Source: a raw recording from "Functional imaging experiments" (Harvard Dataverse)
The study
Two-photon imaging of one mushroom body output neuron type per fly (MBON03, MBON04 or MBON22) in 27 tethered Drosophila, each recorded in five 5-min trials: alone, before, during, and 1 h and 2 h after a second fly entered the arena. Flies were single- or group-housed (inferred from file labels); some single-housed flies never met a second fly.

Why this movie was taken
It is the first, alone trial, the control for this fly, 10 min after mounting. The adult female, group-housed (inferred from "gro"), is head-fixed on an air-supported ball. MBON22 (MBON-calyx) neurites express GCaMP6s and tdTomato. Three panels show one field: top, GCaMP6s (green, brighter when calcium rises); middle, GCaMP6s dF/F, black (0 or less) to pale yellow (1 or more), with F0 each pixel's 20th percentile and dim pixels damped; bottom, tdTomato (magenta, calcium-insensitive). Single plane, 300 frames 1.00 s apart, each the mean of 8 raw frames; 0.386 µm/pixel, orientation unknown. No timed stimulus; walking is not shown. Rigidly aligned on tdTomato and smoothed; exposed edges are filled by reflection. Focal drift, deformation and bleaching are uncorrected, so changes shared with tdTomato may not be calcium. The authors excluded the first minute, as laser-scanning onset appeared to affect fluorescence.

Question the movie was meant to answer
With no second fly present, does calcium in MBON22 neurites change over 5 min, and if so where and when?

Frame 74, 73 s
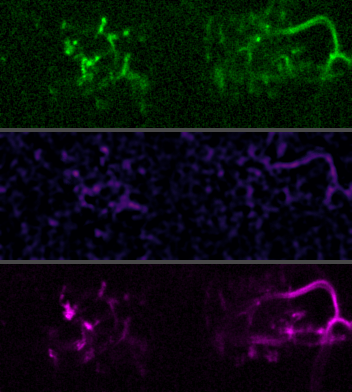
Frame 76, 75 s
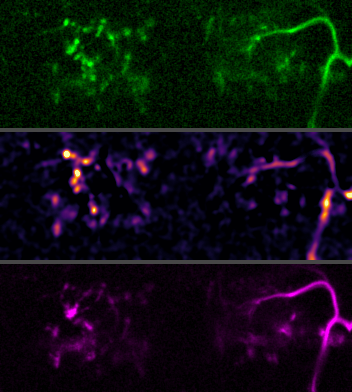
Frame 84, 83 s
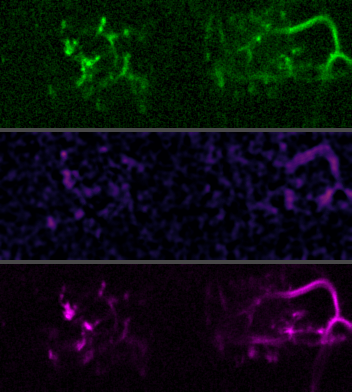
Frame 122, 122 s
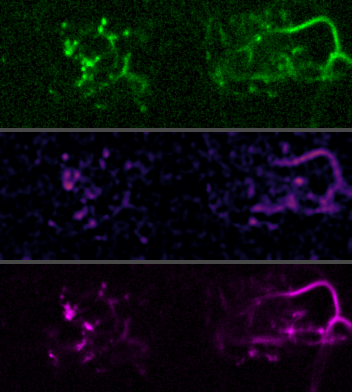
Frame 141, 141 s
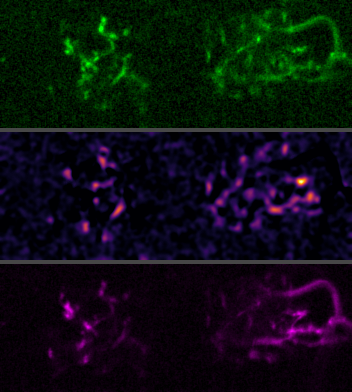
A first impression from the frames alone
Two intermingled sets of labelled processes differ in marker balance and in how much their calcium fluctuates. Seen: some processes are strong in tdTomato and weak in GCaMP6s, and neighbours a few micrometres away are the reverse. By the ratio measurements in the notes, the tdTomato-rich set fluctuates by about 15% and the GCaMP6s-rich set by only about 4%. The background describes one output neuron type, so this split is not explained. Inference: the field may hold two labelled cells, such as the left and right MBON22 (each known to send terminals to both crepines) or an off-target cell in the driver line. Alternatively, one cell may sort the two proteins differently. A third possibility is that the high green-to-red ratio partly reflects high resting calcium, which could leave little room for fractional change. If there are two cells, averaging the whole field would mix a fluctuating cell with a steady one.

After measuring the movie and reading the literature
Two interleaved cells with different calcium time courses
In one fly, a recording labelled as a single type of memory-centre output neuron appears to contain two intertwined cells, possibly the left and right members of the pair, which differ in their red-to-green label balance and whose calcium levels follow different, only weakly related, time courses.

Untested first: this is one fly, no cell was traced, and the source paper was not found. Which cells these are is inference.

The field, recorded as one output neuron type (MBON22), contains two kinds of process. One, including the thick arch, the fork and bright beads in both half-fields, is rich in tdTomato. The other, a finer beaded arbor also in both half-fields, is rich in GCaMP6s. The ratio has two modes in 5 of 5 trials.

In the first trial the tdTomato-rich set varies by about 9-15% and the GCaMP-rich set by 4-7%, close to the first reader's numbers. The contrast is also present in GCaMP6s alone, so it is not made by the division.

The stronger evidence is timing. With focus components removed, left and right tdTomato-rich beads agree (r .91-.96 in 5 of 5 trials), whereas red and green neighbours in the same half-field agree little (-.37 to .27). Timing taken from one half-field predicts the ratio class of pixels in the other in 10 of 10 half-fields (AUC .979-.999; GCaMP6s alone .928-.996). A constant background gives the same result. A simpler version without focus removal gave one weaker value, .81. Along the arch, ratio and timing switch together within about 10 pixels, as if two processes meet.

The amplitude contrast is not fixed. It is clear in three trials, reduced after 2 h, and absent or slightly reversed after 1 h, when the GCaMP-rich set fluctuates by 10-13%. Its tdTomato hardly changes then in the top arbor, which argues against bleed-through, and sensor saturation is not sufficient.

Against full independence: in GCaMP6s alone the sets correlate at .46 and .48 in two trials. The opposed timing after 1 h (r -.30) is seen only in the ratio; in GCaMP6s alone it is .06. I claim different time courses, not independent ones.

Two cells is the best reading (about 88%). Published anatomy supplies candidates: one MBON22 per hemisphere, with terminals reaching both crepines (PMC4273437). I infer left and right MBON22 at about 65-70%; an off-target cell or one compartmentalised cell remains possible. Different signals in left and right members of an MBON type are known in larvae (PMC13537232); in my searches I found no such report for adult MBON22.

Practical consequence, for this fly: the field average mixes the two. In the before trial it follows the tdTomato-rich set (r .91) more than the other (.25), whereas after 1 h the GCaMP-rich set leads (.75 versus .56). A change in the average between trials could reflect which set dominates. In the first trial both follow it equally (.80, .81). Decisive tests: ratio sorting in other MBON22 flies, and labelling or tracing each homologue.

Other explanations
1. One cell with different protein sorting and separate calcium compartments: about 10%. For: thick arch tdTomato-rich, fine arbor GCaMP-rich. Against: both sets have beads on both sides, distant same-class beads share timing better than near opposite-class ones, and class holds at matched brightness (AUC .95-.99). Needed test, not possible here: single-cell labelling.
2. An off-target second cell in the driver line: about 20%; also a two-cell reading. Neither supported nor excluded.
3. High resting calcium or sensor saturation flattening the green set: not sufficient, since that set moves by 10-13% after 1 h and its timing differs. It may contribute in the first trial; resting calcium was not measured.
4. Focus drift: real (first tdTomato component 34-55% of variance). Regressing out six components leaves the split. It can still add to between-set correlation. Under 5% as the whole explanation.
5. GCaMP bleed-through making the green ratio falsely steady: after 1 h, left top green arbor G varies 11.3% and R 2.7%, fractional slope .06; GCaMP6s alone gives the same classes. In LGreenMid and LGreenR in other trials R and G do covary (slope about 1, r up to .97), which I read as focus. Under 3%.
6. Per-frame background subtraction creating common noise in dim-red pixels: tested with constant background, split unchanged.

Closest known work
PMC4273437 (Aso 2014; opened, passages; nearest for identity): MBON22/MB-CP1, one cell per hemisphere, terminals bilateral to the crepine. Same: predicts two interleaved homologues. Differs: fixed anatomy, no activity.
PMC13537232 (larval mushroom body laterality; opened, passages; nearest for activity): larval MBON responses to one-sided odour range from strongly lateralised to nearly symmetric. Same: left and right members of one MBON type can differ. Differs: larva, other MBONs, evoked, no ratio sorting.
PMC7909955 (MB connectome; opened, passages matching MBON22): lists MBON22 and names it among MBON24's partners; nothing on left-right dynamics there.
PMC10945696 (new MBON drivers; opened, no match for MBON22 or calyx).
PMC4575167 (green-to-red GCaMP photoconversion; abstract only): not a likely cause, as red did not follow green calcium after 1 h.
Left as new: different spontaneous calcium time courses in two interleaved processes of an adult MBON22-labelled field, separable by marker ratio, in one fly.

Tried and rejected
Ratio variance alone as the criterion: confounded by brightness and clipping, and its relation to the ratio is not stable (Spearman -.56, -.75, -.70, +.09, -.33 in alone, before, during, after 1 h, after 2 h). Replaced by a cross-field timing test. Green set as permanently steady: rejected by after-1h. Opposed timing after 1 h: present in the ratio (-.30) but near zero in GCaMP6s alone (.06), so I claim only different timing. Full independence: rejected. Set-mean ratio coupling lies outside its shift null in at least three trials (during .38, after-1h -.34, after-2h .42), marginally in main (.27 versus .26), not in before (.21). Fixed lead or lag: sign and lag vary between trials.
Projection or averaging: the plane is single, without projection, but 8-frame averaging, smoothing, axial blur and reflected edges are present. Blur mixes neighbours and would hide a split rather than create one that agrees across half-fields. Edges and saturation were masked or counted. Display scaling is per movie, so absolute ratios are arbitrary; the two-mode shape is not caused by a fixed scale.

